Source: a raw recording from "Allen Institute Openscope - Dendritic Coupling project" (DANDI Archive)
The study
Awake head-fixed mice, free to run on a wheel, watch Gabor-patch sequences and natural movies. After habituation, later sessions violate the patterns. The project asks whether coupling between apical dendrites and cell bodies depends on how well visual input matches predictions.

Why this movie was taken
It is one recording of many, not chosen for what it shows, from a session without violations. Male mouse 656228 (Cux2-CreERT2;Camk2a-tTA;Ai93, 97 days) expresses GCaMP6f in layer 2/3 pyramidal neurons; brightening reports calcium rises. Two planes of the anteromedial visual area were recorded simultaneously by two-photon: left, nominal 54 µm, aimed at apical dendrites (may include upper somata); right, nominal 150 µm, aimed at cell bodies. Bright cells can ghost at the same spot in the other panel. Blank screen 0 to 9.9 s; then regular Gabor sequences to 50.1 s (four 0.3 s images, then 0.3 s blank, every 1.5 s). Mean running speed (2.5 s bins) is 0 until 25 s, then 0 to 3 cm/s. Authors motion-corrected and denoised the data; three raw frames (9.5 Hz) are averaged per frame, about 0.3 s, which limits fast timing. Each panel has its own fixed contrast, so brightness is not comparable between them. Scale not recorded; orientation may be rotated or mirrored.

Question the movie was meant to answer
How does activity in each plane behave during the blank screen and the regular sequences, and is it related between planes?

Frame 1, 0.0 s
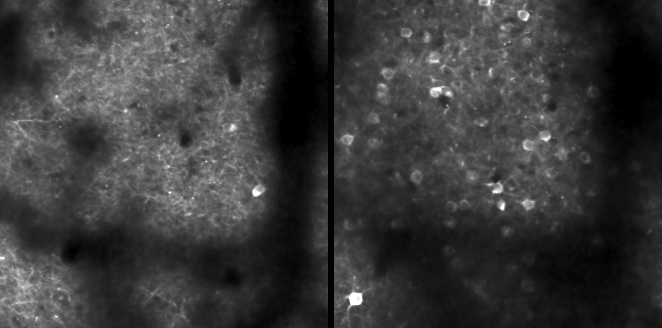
The system is the upper cortex of the anteromedial visual area, where layer 2/3 pyramidal neurons collect input at two levels. Their apical dendrites branch near the surface, where feedback from other areas is known to arrive, while local and feedforward input falls largely nearer the soma. Spikes open calcium channels and can travel back up the dendrites, and dendrites can also generate local calcium events, so the two compartments may rise together or apart. GCaMP6f reports those rises, and the regular Gabor sequences will test whether predictable input engages them.

The mouse is now still before a blank screen, so any activity is spontaneous. The shallow plane is mostly a dense felt of fine processes with a few bright spots, at least one of them soma-sized. In the deeper plane many somata appear as rings, because GCaMP is largely kept out of the nucleus. Vessels, probably at the surface above, shade the broad dark bands shared by both planes, hiding much of the activity there.

One soma near the deep plane's edge is very bright, with its dendrites visible. It may be firing, or simply hold more indicator or high resting calcium; a single frame cannot separate these.

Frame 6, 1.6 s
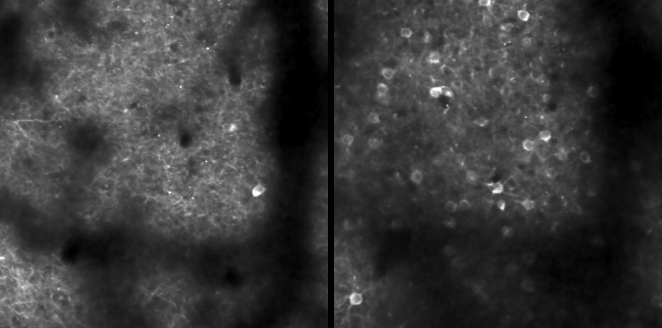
The brightest deep neuron is recovering from a burst of calcium entry that began before the movie did. Its soma falls from a solid, saturated spot to a ring within about 0.6 s, then dims more slowly to baseline by 1.6 s, and its dendrites fade too. This settles the earlier question: much of that brightness was activity, not just extra indicator. Pumps and exchangers are probably clearing the calcium after a run of spikes, with GCaMP6f's unbinding adding to the delay. The ring, hidden at first by saturation, is the cytoplasm around a nucleus with little indicator.

A few other deep somata, one near the same side of the field and two beside the cell with visible dendrites, also fade, while most neighbours hold steady. They may have shared a spontaneous event, but its onset is not recorded.

The shallow plane shows a matching local decline. Short processes close to the bursting cell's lateral position start bright and lose most of their signal by 0.6 s, alongside the soma. They are offset from it, so they are not simple ghosts and may be its apical branches, loaded by back-propagating spikes, but no path joins them.

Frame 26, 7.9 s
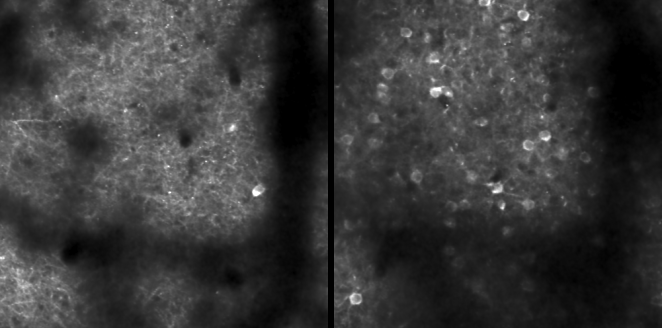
With the mouse still and the screen blank, the deep somata stay mostly near baseline. The neuron that opened the movie with a burst has settled into a stable ring and does not fire strongly again, so its calcium clearance is largely complete.

The shallow plane's activity is sparse and local. Two points glow at 1.6 to 2.5 s and fade by about 3.8 s; a few others, including a short pair of spots, light up around 5.7 s, and a small cluster peaks at 7.2 s. Each soon returns to baseline while the surrounding felt holds steady. These are probably brief calcium entries in spines or short dendritic stretches, driven by spontaneous synaptic input, but a spot could also be an ascending dendrite cut in cross-section and carrying a back-propagating spike, or an axonal bouton.

No clear somatic rise accompanies them in the deep plane, but small deep processes do. A few deep points brighten weakly at 5.7 s, and at 6.9 to 7.2 s a single short process rises and falls with the shallow cluster, a little to one side of it. That would suit an ascending dendrite crossing both planes, although one event cannot show it.

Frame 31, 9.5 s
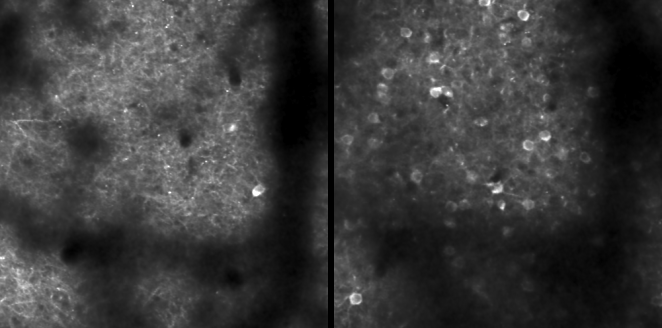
One deep-plane neuron fires a brief spontaneous event while the screen is still blank and the mouse is still. In the bright cluster, the soma on the side toward the vessel gap is near baseline at 8.2 s, jumps to nearly solid brightness at 8.5 s, is partly dimmed by 8.8 s and is close to its earlier level by 9.1 s. A rise within one frame and a fall over about 0.6 s suit a short burst of spikes, with calcium entering quickly through voltage-gated channels and being cleared more slowly. The small load probably explains why it recovers sooner than the neuron that opened the movie.

Its touching neighbour barely changes, so this looks like one cell's own drive rather than a shared network event. The shallow plane shows no matching broad rise, only isolated flickering points. Its apical branches cannot be traced there, so whether the spikes reached them remains open.

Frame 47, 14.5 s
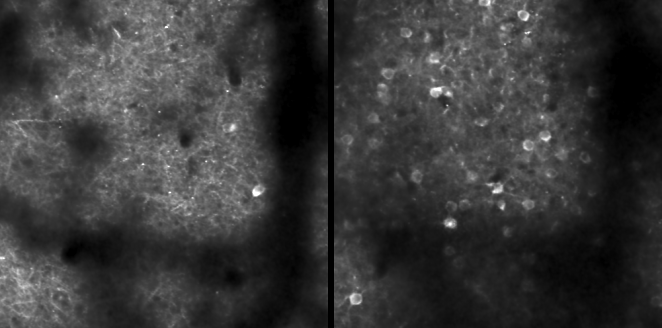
Three regular Gabor sequences have now run and a fourth is just beginning, yet most neurons stay near baseline. Onset therefore recruits no broad calcium rise in either plane. Sparse firing is common in layer 2/3, and many cells here may not be tuned to these patches.

One small group does act together. From 11.7 to 12.3 s, during the second sequence, several mid-field deep cells and processes brighten, along with at least three short dendrite-like stretches in the shallow plane, and all are near baseline by 12.9 s. They rise and peak within about a frame of each other and lie apart, so shared input is likely, with back-propagating spikes a possible cause of the shallow part. At 13.6 s a branched shallow process, beyond the vessel shadow, glows without a clear deep partner, and elsewhere a short deep process and a laterally offset shallow spot brighten together.

At 14.5 s a dim soma beside that shadow becomes one of the brightest deep cells, probably through a spike burst. Its calcium was already edging up from about 13.6 s and was half-way to its peak at 14.2 s, before the sequence starting near 14.4 s could have driven the first of it.

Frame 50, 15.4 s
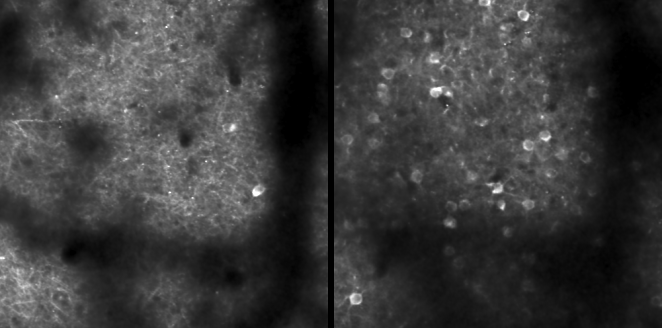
The neuron beside the vessel shadow is clearing the calcium from its burst. Its soma, brilliantly filled at 14.5 s, is a little dimmer at 14.8 s and well down by 15.1 s, and it fades further by 15.4 s. This smooth decline fits a short run of spikes followed by calcium extrusion and GCaMP6f unbinding. It occurs while the fourth sequence is still on screen, so the later images are not keeping the cell strongly active. Because its calcium began to climb before this sequence started, a pure response to the onset is unlikely; a late response to the previous sequence or a spontaneous burst both remain possible.

In the shallow plane, a small branch point to one side of this soma glows faintly at 14.5 to 14.8 s and fades with it, so it could belong to the same cell, though no path joins them. A brighter short process far across the field also fades, nearly vanishing by 15.1 s, but a short deep process nearer to it was active at the same time and is a likelier partner. Most other somata and the surrounding neuropil hold steady, so the sequence still recruits few visible cells.

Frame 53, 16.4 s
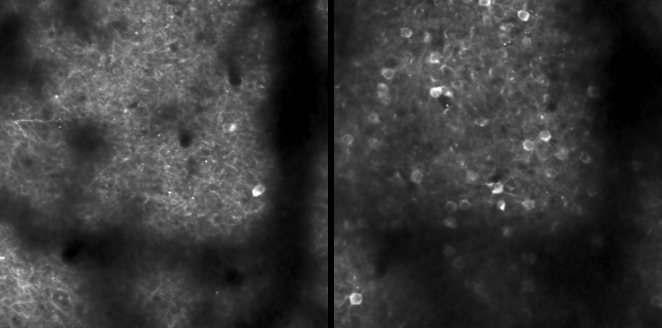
The neuron beside the vessel shadow has largely finished clearing the calcium from its burst. Its soma keeps dimming through the short blank after the fourth sequence and is a faint ring by 16.1 to 16.4 s, close to how it looked before it fired. The fifth sequence began at about 15.9 s, yet the cell shows no second rise. Together with the earlier rise beginning ahead of its sequence, this speaks against a reliable response to Gabor onset, although one missed trial cannot exclude a weak or variable one.

A small, wedge-shaped soma next to the cell with visible dendrites brightens modestly at 16.1 to 16.4 s. This may be a few spikes near sequence onset, but the rise is small and untested by repetition. Elsewhere the somata and the shallow felt stay near baseline, with no widespread rise in either plane, so the switch from blank to patterns again recruits few visible cells.

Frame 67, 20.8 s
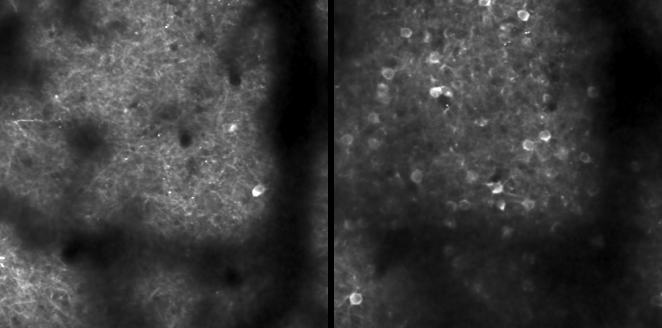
Local dendrite-like processes, rather than groups of cell bodies, carry the clearest activity as the regular sequences continue. In the shallow plane, beyond the vessel shadow, two short, roughly parallel stretches light up at 18.6 s, absent at 18.0 s and gone by 19.2 s. They could be branches of one dendrite calcium-loaded by a back-propagating spike or a local dendritic event, though axons are possible. The bright deep soma in that region stays steady, but no path connects it to these processes, so this does not show uncoupling.

At 20.2 s, a short process near the upper somata of the deep plane and a shallow spot brighten together, then weaken by 20.8 s. The same two rose together at about 13.6 to 14.8 s. They are laterally offset, so a simple ghost is unlikely, and the repeat makes one ascending dendrite crossing both planes more plausible, though shared input could do the same.

The wedge-shaped soma slowly dims, suggesting calcium clearance. The neuron beside the vessel shadow shows no comparable burst in these frames, weakening a reliable Gabor-onset response. Both flashes fall near sequence ends, too few to establish timing.

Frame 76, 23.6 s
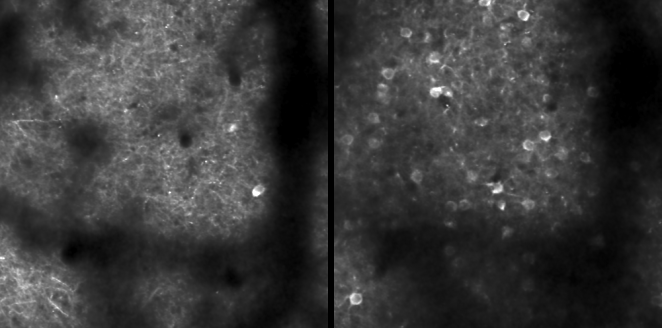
Brief calcium entry into isolated processes again dominates as the regular sequences continue with the mouse still. In the deep plane, a short process between the bright cluster and the cell with visible dendrites begins to glow at 22.1 s, is brightest at 23.0 s, weakens by 23.3 s and is nearly gone by 23.6 s. It may be a dendrite carrying back-propagating spikes from a soma outside this plane, or a local dendritic event. Several small shallow segments, about five in a loose group, flash at 22.7 to 23.0 s and fade by 23.6 s. The brightest follows the deep process closely in time, and its lateral offset argues against a ghost. It could be the same obliquely rising dendrite, with the others its branches, but no continuous path shows this.

One deep soma at the field's flank brightens from 21.4 s, peaks at 21.7 s and largely recovers by 22.7 s, suggesting a few spikes around a sequence boundary. Shallow stretches beyond the vessel shadow light up at 23.3 to 23.6 s, the same region active at 18.6 s, without an evident deep partner. Most somata hold steady, so recruitment remains sparse and coupling is suggested rather than shown.

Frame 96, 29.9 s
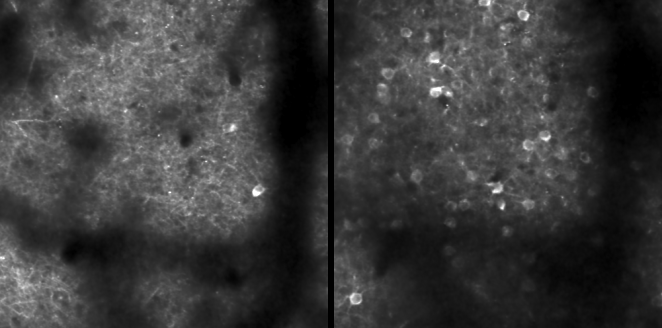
The neuron beside the vessel shadow that burst at 14.5 s fires again, and this calcium load lasts longer. Its soma starts to rise at 25.2 s, is brilliant by 25.5 s and stays near that level until about 27.1 s, so spiking probably continues for more than a second before clearance brings it to baseline by 29.9 s. The shallow branch point that glowed with its first burst brightens again at 25.2 to 25.5 s and fades within a frame or two.

This burst falls near the start of running, but the first came with the mouse still. In this visual area running tends to go with lower average activity during stimuli (PMC8967903), so one event cannot be credited to locomotion.

Shallow processes beyond the shadow and far across the field also light up around 25.8 s and have largely faded by 26.8 s.

At 27.7 s a second soma along the shadow peaks. At 28.4 to 29.0 s a small group follows: a flank soma, a process near the bright cluster, and a diffuse soma-sized body that brightens together with a long, offset shallow process. Most other cells hold steady, so running onset brings no broad recruitment, only a few staggered events.

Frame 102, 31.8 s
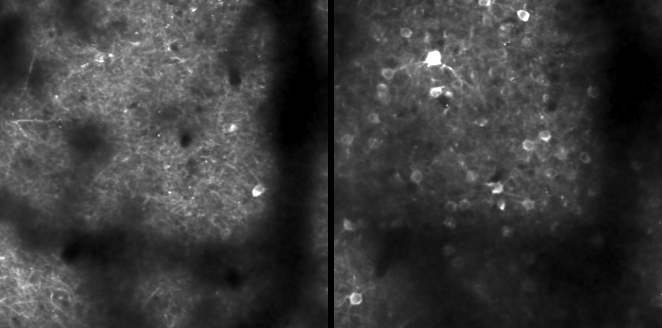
A deep neuron in the bright cluster fires the strongest burst since the movie's opening, and this one offers a clear hint of coupling between planes. Its soma is only slightly raised at 31.2 s, nearly filled at 31.5 s and saturated with calcium at 31.8 s, so spiking probably continues across frames. Dendrites on opposite sides of the soma brighten with it, probably carrying back-propagating spikes. The touching pair beside it stays steady, which argues against a purely local shared event.

Shallow processes light up directly above this soma and some distance to either side, the first already rising at 31.5 s and more of them clear at 31.8 s. The spot above could be partly ghost, but it is elongated, and the offset stretches cannot be simple ghosts. They may be its apical tuft, loading as back-propagation grows, though no continuous path proves it.

The burst is part of a small staggered group. A soma near the field's edge fires first, at 30.9 to 31.2 s, around a sequence onset, and is still clearing at 31.8 s, when a flank soma beside the vessel shadow also begins to rise. Recruitment remains sparse, but these few cells are active within about a second of each other.

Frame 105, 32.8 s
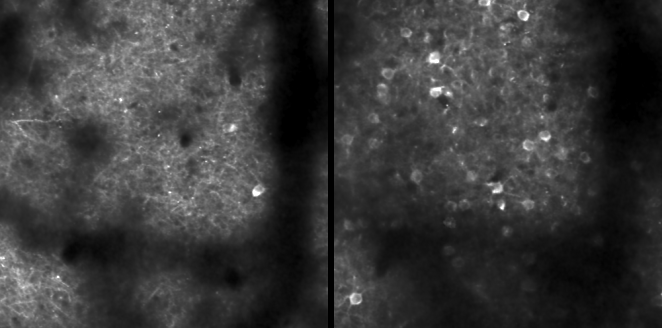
The bright-cluster neuron is now clearing the calcium from its burst, thin branches first. Its soma stays saturated at 32.2 s, but the dendrite on one side is already weaker and the far part of the opposite one is thinning. By 32.8 s the soma is dimming and uneven as its cytoplasm separates again from the nucleus. In layer 5 cells too, calcium signals decay more slowly in the soma than in dendrites (PMC6974354); high surface-to-volume ratio probably helps, though a smaller initial load would look similar.

The shallow stretches do not all follow one course. The one overhead and some to the side weaken by 32.2 s, before the soma, but another offset stretch and a long flank process peak only then. The long process rises again with the diffuse deep body it accompanied at 28.4 s, so it probably belongs to another cell. The flank soma beside the vessel shadow also peaks at 32.2 s.

Between this cluster and the cell with visible dendrites, the short deep process active at 22.7 to 23.0 s flares again at 32.5 s, and the same offset shallow segment flares with it, with nearly identical timing. This repeat favours one dendrite crossing both planes. Two events do not establish visual drive.

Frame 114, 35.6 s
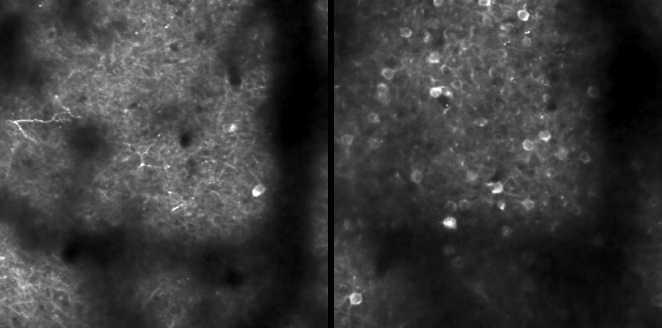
The neuron along the vessel shadow that burst at 14.5 and 25.5 s takes on another large calcium load, this time in steps. Its soma is faint at 33.4 s, modestly raised at 33.7 to 34.0 s, near solid by 34.7 s, dips slightly at 35.0 s and is back up at 35.3 to 35.6 s, suggesting a few spikes followed by a stronger run with a second volley. The rise starts around the blank between sequences, so a simple response to Gabor onset is unlikely.

In the shallow plane, a forked dendrite and a short pair of stretches light up abruptly at 35.3 s, with that second volley and over a second after the soma began to rise. The fork's branch point is the spot that also glowed with the two earlier bursts, so this branch has now joined all three. It could be the cell's own tuft, reached only by some of its spikes, or a dendrite sharing its input; no path joins them.

At 35.6 s a long dendrite near the far flank brightens across its branches, consistent with a back-propagating spike or a widespread dendritic event, without a clear deep partner. Meanwhile the bright-cluster neuron returns to a ring by about 33.7 s. Recruitment stays sparse.

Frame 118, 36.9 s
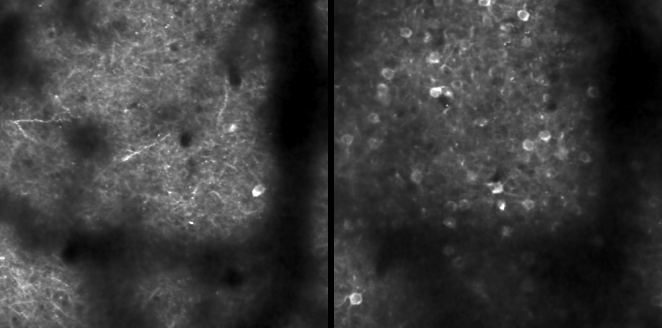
A far-flank dendrite reaches its calcium peak and then recovers as a single unit. At 35.9 s its stem, side branch and fine twigs are all brighter than at 35.6 s, and they fade together through 36.9 s. Such branch-wide entry suits back-propagating spikes or a regenerative dendritic event better than input to a few spines. No deep soma clearly brightens with it, but its parent may lie outside the imaged area. It rises soon after a sequence onset, though one event cannot show visual drive.

The forked process and short pair lose their signal by 35.9 s, while the soma beside the vessel shadow is only partly dimmed, reaching a faint ring by 36.3 s.

A different, straight shallow dendrite takes up calcium at 36.6 s, near the sequence's end, and is bright along more of its length at 36.9 s. This may be growing load rather than a travelling wave, which these frames cannot resolve. The wedge-shaped deep soma also brightens modestly by 36.9 s, but its lateral offset leaves any link unproven.

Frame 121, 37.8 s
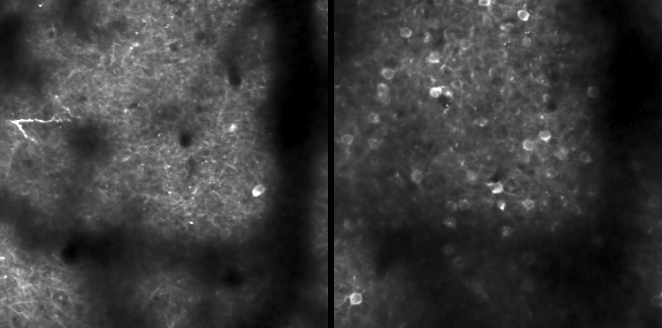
The far-flank dendrite takes up calcium a second time before it has fully recovered, but this load is somewhat smaller and less even. Its branches are still faintly visible at 37.2 s, brighten at 37.5 s and glow intensely by 37.8 s. The stem and side branch near the field's edge reach nearly the brightness they had at 35.9 s, while the far twigs, strongly lit the first time, rise much less. Back-propagating spikes or a regenerative dendritic event remain likelier than input to a few spines, and the weaker twigs suggest that the event spread less fully, perhaps from fewer spikes or a branch point that passed them on less well. The branch point at the field's edge is brightest, so the parent dendrite may continue outside it. No deep soma visibly rises with it. Both events follow sequence onsets, at different delays, which is suggestive but not proof of visual drive.

The straight shallow dendrite loses most of its signal by 37.2 s, so its calcium entry was brief. A short shallow stretch elsewhere brightens by 37.8 s. The deep somata mostly hold steady, leaving this activity largely dendritic within the imaged area.

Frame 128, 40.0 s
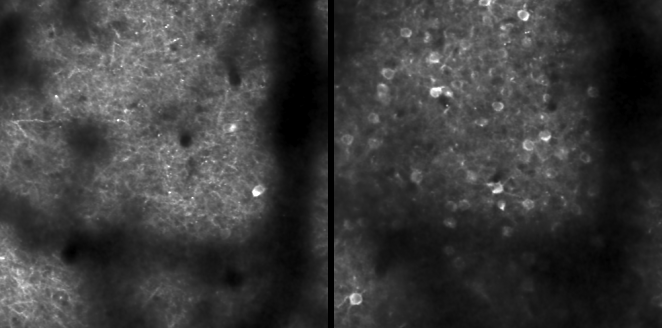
The far-flank dendrite clears its second calcium load and takes on no third. Stem and side branch dim steeply by 38.5 s, then only slowly, with a faint outline left at 40.0 s. The quick drop suits efficient extrusion from thin branches. The slow tail may reflect lingering calcium, weak further entry or high resting indicator. A new sequence begins at about 38.4 s, yet no comparable load follows, so any visual drive on this dendrite is not reliable across repeats.

The soma beside the vessel shadow that carried three earlier bursts rises again at 39.1 s, peaks at 39.4 s, late in the sequence, and is faint by 40.0 s. This load is smaller than the others, and the forked shallow dendrite that joined those stays dark, which would suit too few spikes to reach the branch. A mid-field soma brightens as a ring by 40.0 s, suggesting a few spikes.

An angled shallow process lights up at 39.1 s and weakens from 39.4 s. Around the same time the short deep process near the upper somata and its offset shallow spot, last seen together at 35.3 s, rise together once more, again as one dendrite crossing both planes might.

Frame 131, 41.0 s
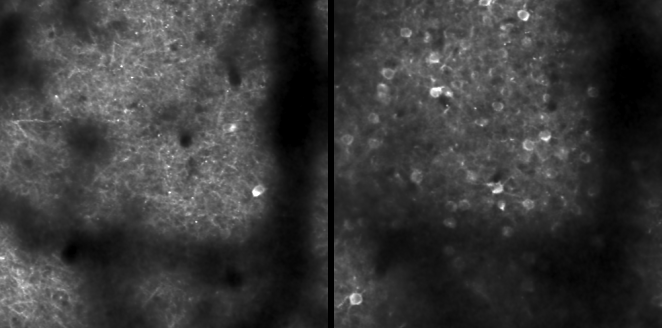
Both planes are mostly clearing calcium or resting while almost a full regular Gabor sequence plays, from about 39.9 s to the end of this interval. The mid-field deep soma that had formed a bright ring at 40.0 s climbs slightly further, peaks at 40.3 s, is a little lower at 40.7 s and has lost about half its signal by 41.0 s. That load fits a short run of spikes, and because it was already rising at 39.7 s, before the sequence began, the new patches are unlikely to have caused all of it.

In the shallow plane, a short stretch beside a small dark gap loses its signal within a frame or two, while a tiny point appears at 40.7 s and persists at 41.0 s, probably a spine, bouton or dendrite in cross-section. The far-flank dendrite keeps only a faint outline and again takes up no fresh load after a sequence onset, further weakening the case for reliable visual drive. No soma and nearby process clearly rise together here, so this interval adds little on coupling.

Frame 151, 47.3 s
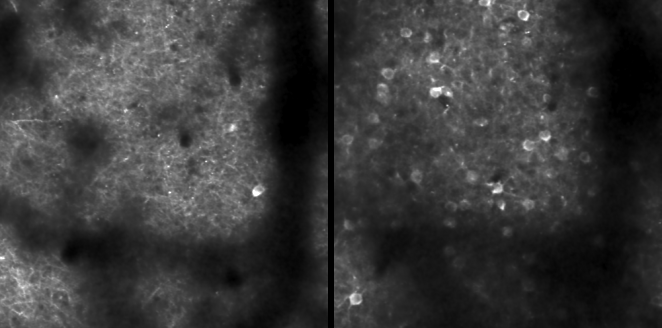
The mid-field deep soma fires again before it has recovered. Its ring is at about half strength at 41.0 s, rebounds nearly to its earlier peak at 41.3 s and then fades to a faint trace by about 42.6 s. Two other deep sites, toward the flank away from it, also brighten between 41.3 and 42.2 s, so a few cells are briefly active together in one sequence and the blank before the next.

A deep neuron at the vessel shadow's edge, near the field's flank, takes on a brief, larger load later, probably from a short spike burst. Its soma is barely visible at 45.1 s, bright with a short process at 46.3 s, brightest at 46.6 s and only slightly raised by 47.3 s. It peaks about 0.7 s after a sequence onset; the same cell fired around 32.2 s, later in its sequence, and stayed quiet through most other onsets, so its firing is not tied reliably to one image. The shadow covers the shallow tissue directly above it, so dendritic coupling cannot be judged.

In the shallow plane, several short stretches and points glow around 45.1 to 45.4 s and most have faded by 46.3 s. The far-flank dendrite keeps only its outline, and activity stays sparse.

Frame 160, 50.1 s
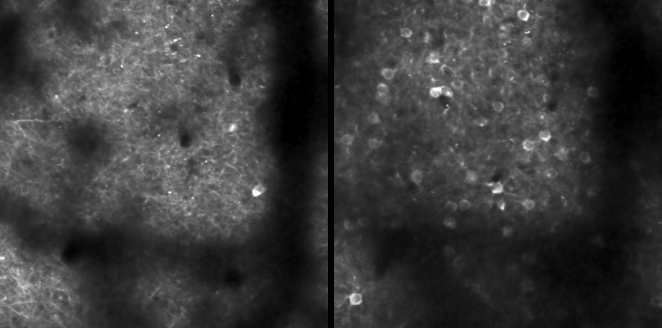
Brief calcium entry into thin processes again outweighs somatic firing as the last two regular sequences play. In the shallow plane, a point beside a steadily bright spot lights up at 48.2 to 48.5 s and is largely gone by 49.2 s, probably a spine, bouton or dendrite in cross-section. At 50.1 s, as the final sequence ends, several separate points and short stretches brighten together, mostly absent a frame earlier. They may be parts of one tuft dipping in and out of the plane, or several processes sharing input.

The short deep process near the upper somata, close to their lateral position, is already bright at 49.8 s, and its usual shallow partner spot rises modestly with it, as in their earlier joint events. An ascending dendrite carrying back-propagating spikes would explain this recurring pair and perhaps the wider group, but no continuous path or active soma confirms it.

The mid-field deep soma that fired around 40 to 41 s appears as a clearer ring at 50.1 s, suggesting a few more spikes, while the flank neuron that fired at 46.3 s returns to background. Most somata hold steady, so recruitment remains sparse to the end of the sequences.

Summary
Layer 2/3 pyramidal neurons of the anteromedial visual area collect input on apical dendrites near the surface and closer to their somata. Spikes, back-propagation and local dendritic events can all admit calcium, which GCaMP6f reports until it is cleared.

During the blank screen, with the mouse still, one deep neuron recovered from a large burst (0 to 1.6 s) while shallow processes near it faded too; another fired briefly (8.5 s), and scattered shallow points flashed. Regular Gabor sequences brought no broad recruitment. Small groups acted together at 12.0, 28.4 and 30.9 to 32.2 s. One soma beside the vessel shadow took on calcium at 14.5, 25.5 and 34 to 35.6 s and weakly at 39.4 s, one in the bright cluster at 31.5 to 32.2 s, a mid-field cell twice around 40.3 and 41.3 s, and a flank cell at 32.2 and 46.6 s. A far-flank dendrite filled across its branches at 35.9 s and less fully at 37.8 s. Running began after 25 s without a population-wide rise.

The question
The movie answers this partly. Activity is sparse in both planes during the blank (0 to 9.9 s) and the sequences, with mostly somatic bursts in the deep plane and brief, local flashes in the shallow one. Neither plane rises broadly at sequence onset, and averaging over sequences gave no clear preferred phase. In both planes the strongly active share of the tissue was more than twice as large after 25 s as before, but other recordings do not show this consistently, so it cannot be credited to the patterns or to running.

The planes are related. Their active shares rise and fall together within a frame (correlation about 0.4, about 0.2 without the 31 to 33 s group). Particular pairs repeat: a deep process and an offset shallow spot rose together at 13.6 to 14.8, 20.2, 27.5, 35.3, 39.1 and 49.8 s; another such pair at 23.0 and 32.5 s; a diffuse deep body and a long shallow process at 28.4 and 32.2 s. Offsets argue against simple ghosts. These probably include single neurons seen in both planes, but shared input could do the same and no process was traced between them.

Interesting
1. The far-flank dendrite loaded its stem, side branch and twigs together, and about two seconds later filled again with its far twigs much weaker. Back-propagating spike runs or regenerative dendritic events could do this, the second spreading less fully. The filling is clear; its cause is not. Faster imaging with simultaneous somatic recording, or blocking NMDA receptors locally, would help separate them.

2. A forked shallow dendrite joined the three large bursts of the soma beside the vessel shadow, but not its small fourth, and in the third it lit only with a second volley, over a second after the soma began to rise. It may be a tuft branch that only strong firing invades; in layer 5, many smaller somatic events fade before the tuft (PMC6974354). The coincidence is measured, the shared cell a guess. Tracing the dendrite in a stack, and looking for soma-only events across the full session, would test it.

3. The bright-cluster neuron's thin branches dimmed before its soma (32.2 to 32.8 s). High surface-to-volume ratio may speed extrusion, but a smaller load or somatic saturation could mislead. I am moderately confident of the order, less of the reason. Unsaturated imaging of matched calcium loads in traced branches would test it.

